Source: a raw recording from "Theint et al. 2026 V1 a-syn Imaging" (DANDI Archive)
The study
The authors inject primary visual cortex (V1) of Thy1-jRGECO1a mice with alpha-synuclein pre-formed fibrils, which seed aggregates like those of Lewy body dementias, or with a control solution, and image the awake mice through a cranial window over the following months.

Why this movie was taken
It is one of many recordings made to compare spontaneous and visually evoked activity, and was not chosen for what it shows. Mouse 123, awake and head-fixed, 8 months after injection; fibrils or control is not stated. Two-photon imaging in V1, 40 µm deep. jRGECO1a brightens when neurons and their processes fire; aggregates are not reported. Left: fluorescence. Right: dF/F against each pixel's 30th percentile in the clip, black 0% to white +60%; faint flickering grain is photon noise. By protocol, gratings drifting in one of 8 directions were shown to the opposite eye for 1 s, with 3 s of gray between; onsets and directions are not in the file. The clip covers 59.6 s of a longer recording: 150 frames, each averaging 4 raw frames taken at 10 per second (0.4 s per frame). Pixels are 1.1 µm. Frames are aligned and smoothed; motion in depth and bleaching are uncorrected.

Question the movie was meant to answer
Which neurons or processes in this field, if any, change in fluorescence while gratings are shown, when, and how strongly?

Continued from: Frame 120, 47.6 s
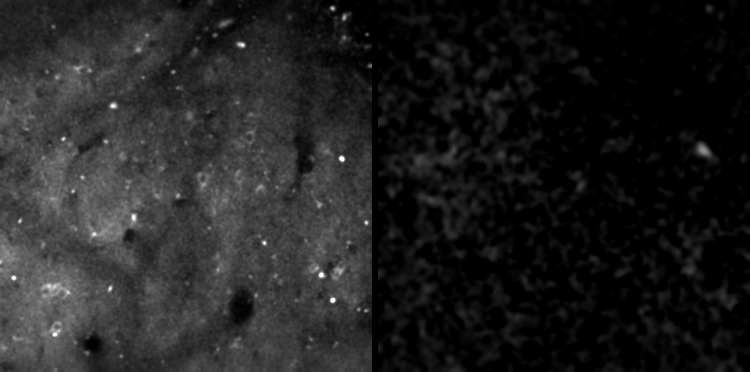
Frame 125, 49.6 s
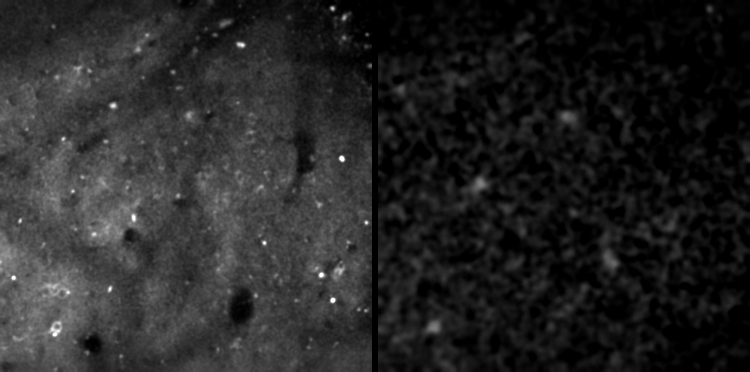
The superficial network produces another short wave, with individual cells joining in sequence. The neuropil is nearly silent at 48.0 s while one central ring-shaped cell brightens modestly and the spot beside the elongated vessel fades, consistent with calcium clearance in that structure. At 48.4 s the angular neuron far from the largest vessel brightens to about 40%, and a cell between the central rings and the elongated vessel joins it. Diffuse dF/F becomes broad at 48.8 s, when an upper central ring peaks, then largely subsides by 49.6 s.

The compact upper-central structure rises at 48.8 s, peaks near 30% at 49.2 s and is still raised at 49.6 s, while the central rings keep their outlines. Renewed local calcium entry is therefore likely, 4 s after its 44.8 to 46.0 s signal and in step with its earlier peaks.

At 49.6 s the angular neuron is silent again, its rim dim in the same place. The lowest ring-shaped cell is raised to about 25%, and new spots left of centre and above the largest vessel are probably separate local signals. This wave follows the 44.8 s rise by 4 s. The 46.4 s wave between them shows that spontaneous activity is mixed in, but it does not exclude a grating response underneath.

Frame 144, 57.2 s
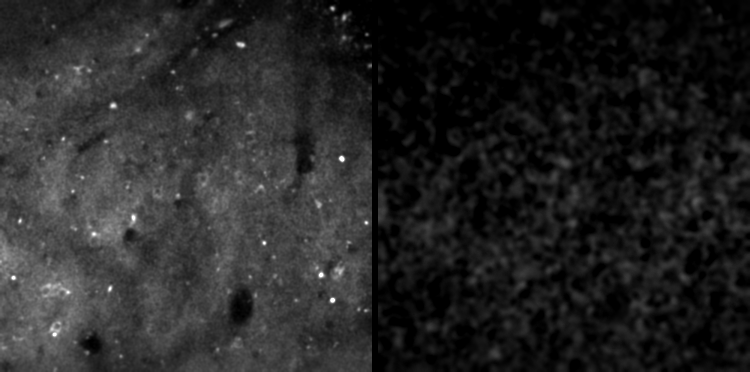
The superficial network continues as sparse single-cell firing, then a broad wave, a silence, a local wave and a second silence. At 50.8 s one central ring-shaped cell lights up above 40% over a weak diffuse rise, its rim bright around an indicator-free centre with a short process; position and shape mark it as the cell that flared at 24.0 s. Its signal is gone by 52.0 s, so a brief burst of firing is likely. The compact upper-central structure stays weakly active in silent neuropil at 50.0 and 50.4 s and is raised again from 52.4 to 53.2 s, after the neuropil has quieted.

Diffuse dF/F is broad from 51.6 to 52.4 s, at first strongest on the angular neuron's side, with a short streak, perhaps a dendrite, and an edge spot; by 52.4 s it is stronger on the opposite side. It is almost gone by 52.8 s.

At 55.2 s a further wave favours the tissue beside the elongated vessel, where several cells reach about 25%, against roughly 4% near the angular neuron. By 56.0 s the whole field is at or below baseline, with the central rings still visible. The weak rise at 57.2 s again spares the angular neuron's side. Input thus reaches different parts of the field at different times; no grating link can be shown for these waves.

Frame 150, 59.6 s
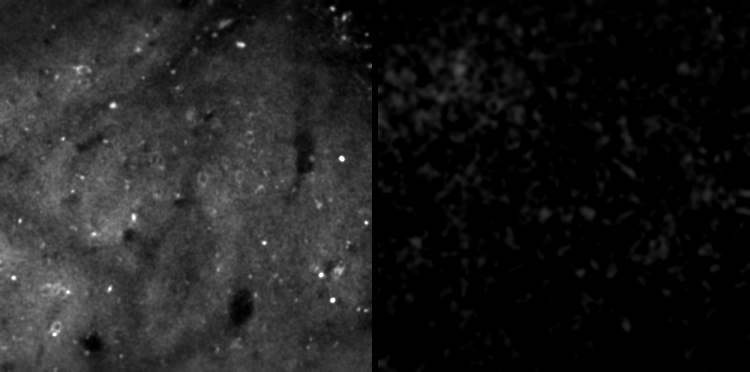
The superficial network ends the clip with sparse, brief local signals over mostly quiet neuropil. The diffuse rise at 57.2 s is gone by 57.6 s, as fast clearance of jRGECO1a allows once input stops. A short process beside the elongated vessel is faintly raised then and brighter at 58.0 s, when the triangular cell below the largest vessel also brightens; both fade by 58.4 s. The angular neuron stands out at that moment, about 25% within a weak rise, then fades by 58.8 s. Its site is only slightly raised at 59.6 s with the surrounding tissue, so renewed firing is unproven. The compact upper-central structure, faint at 58.8 s, peaks weakly at 59.2 s and is lost by 59.6 s, off its usual timing.

Over the whole clip, the neuropil is partly in step with a 4 s cycle, as a grating every 4 s would cause: averaged over 15 cycles, dF/F is 6 to 7% at 0.8 to 1.2 s after each multiple of 4 s and 2% just after, with a smaller rise near 2.8 s. The compact upper-central structure follows this most faithfully, rising in that part of 14 of 15 cycles. The triangular cell, angular neuron and lowest ring-shaped cell show no secure locking. Some activity is thus probably evoked, although without onsets no single event can be assigned.

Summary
In superficial V1, probably layer 1, dendrites, axons and a few cell bodies take up calcium when driven, and jRGECO1a reports it. Two kinds of signal appeared. Diffuse neuropil waves rose and collapsed within about 0.4 to 2 s, peaking for example near 4.8, 7.2, 10.8, 13.2, 16.8, 22.8, 28.0, 34.8, 36.8, 48.8 and 52.0 s, with near silence between (10.0, 30.4, 42.8, 56.0 s). Their one-frame collapses fit the indicator, whose signal halves in 0.11 to 0.18 s in Thy1-jRGECO1a mice [PMC6181368]. Cells, vessels and bright spots kept their outlines during waves, so shared synaptic drive explains them better than depth motion. Some waves crossed the field in about a second or less (12.8 to 14.0 s, 22.0 to 22.8 s).

Single cells followed their own courses. The triangular cell was bright at 0, 5.6, 17.2, 25.6, 40.4 and 42.0 s. The angular neuron neared the ceiling at 18.8 s and cleared by 20.4 s. One central ring-shaped cell flared at 24.0 and 50.8 s. The compact upper-central structure brightened near 4.8, 16.8, 20.8, 29, 45 and 49 s. These are probably firing or local calcium entry.

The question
The movie answers this partly. Onsets and directions are missing, but the protocol's 4 s cycle is detectable. Averaged over 15 cycles, neuropil dF/F across most of the field reaches 6 to 7% at 0.8 to 1.2 s after each multiple of 4 s, falls to about 2%, and has a smaller second rise near 2.8 s. Locking this strong would arise by chance about once in 700 times. It is absent at other periods tested from 2.8 to 5.2 s, recurs in three other grating clips of this study and is missing in two black-screen clips. Part of the neuropil activity is therefore probably visually evoked. The compact upper-central structure is the best local candidate: about 15 to 18% at that phase against about 4% outside the response, in 14 of 15 cycles, and beyond what the neuropil explains. The largest transients, in the triangular cell (0 s), angular neuron (18.8 s) and lowest ring-shaped cell (10.8 s), all near +60%, show no secure locking, so they may be spontaneous, or tuned to directions shown rarely. Waves only 1.6 to 3 s apart show that spontaneous or state-driven activity is mixed in. Delay from onset and direction preference cannot be read here.

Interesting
1. Ring-shaped and angular cells lie at 40 µm, where Thy1 lines, which mainly label projection neurons, would be expected to show few somata. They could be layer 1 neurons or superficial layer 2 pyramidal cells. That they are neurons is likely; their type is unknown. A z-stack and staining for GABA and pyramidal markers in matched tissue would test it.

2. The compact upper-central structure keeps step with the 4 s cycle and often outlasts the neuropil wave (29.6, 46.0, 50.4 s). It could be a dendritic segment, bouton or small cell with visual input of its own. Confidence in the locking is good, in its identity low. Aligning the recording to the stimulus log would give its latency and tuning; pupil and running records would test whether arousal carries the rhythm.

3. Many compact bright spots kept their places and brightness from 0 to 59.6 s, with no change during waves. jRGECO1a accumulates in lysosomes in an unresponsive form [PMC4846379, PMC6181368], the most likely explanation; lipofuscin could add to it. Staining for LAMP-1 and phosphorylated alpha-synuclein, with spectral imaging of unlabelled littermates, would tell these apart.

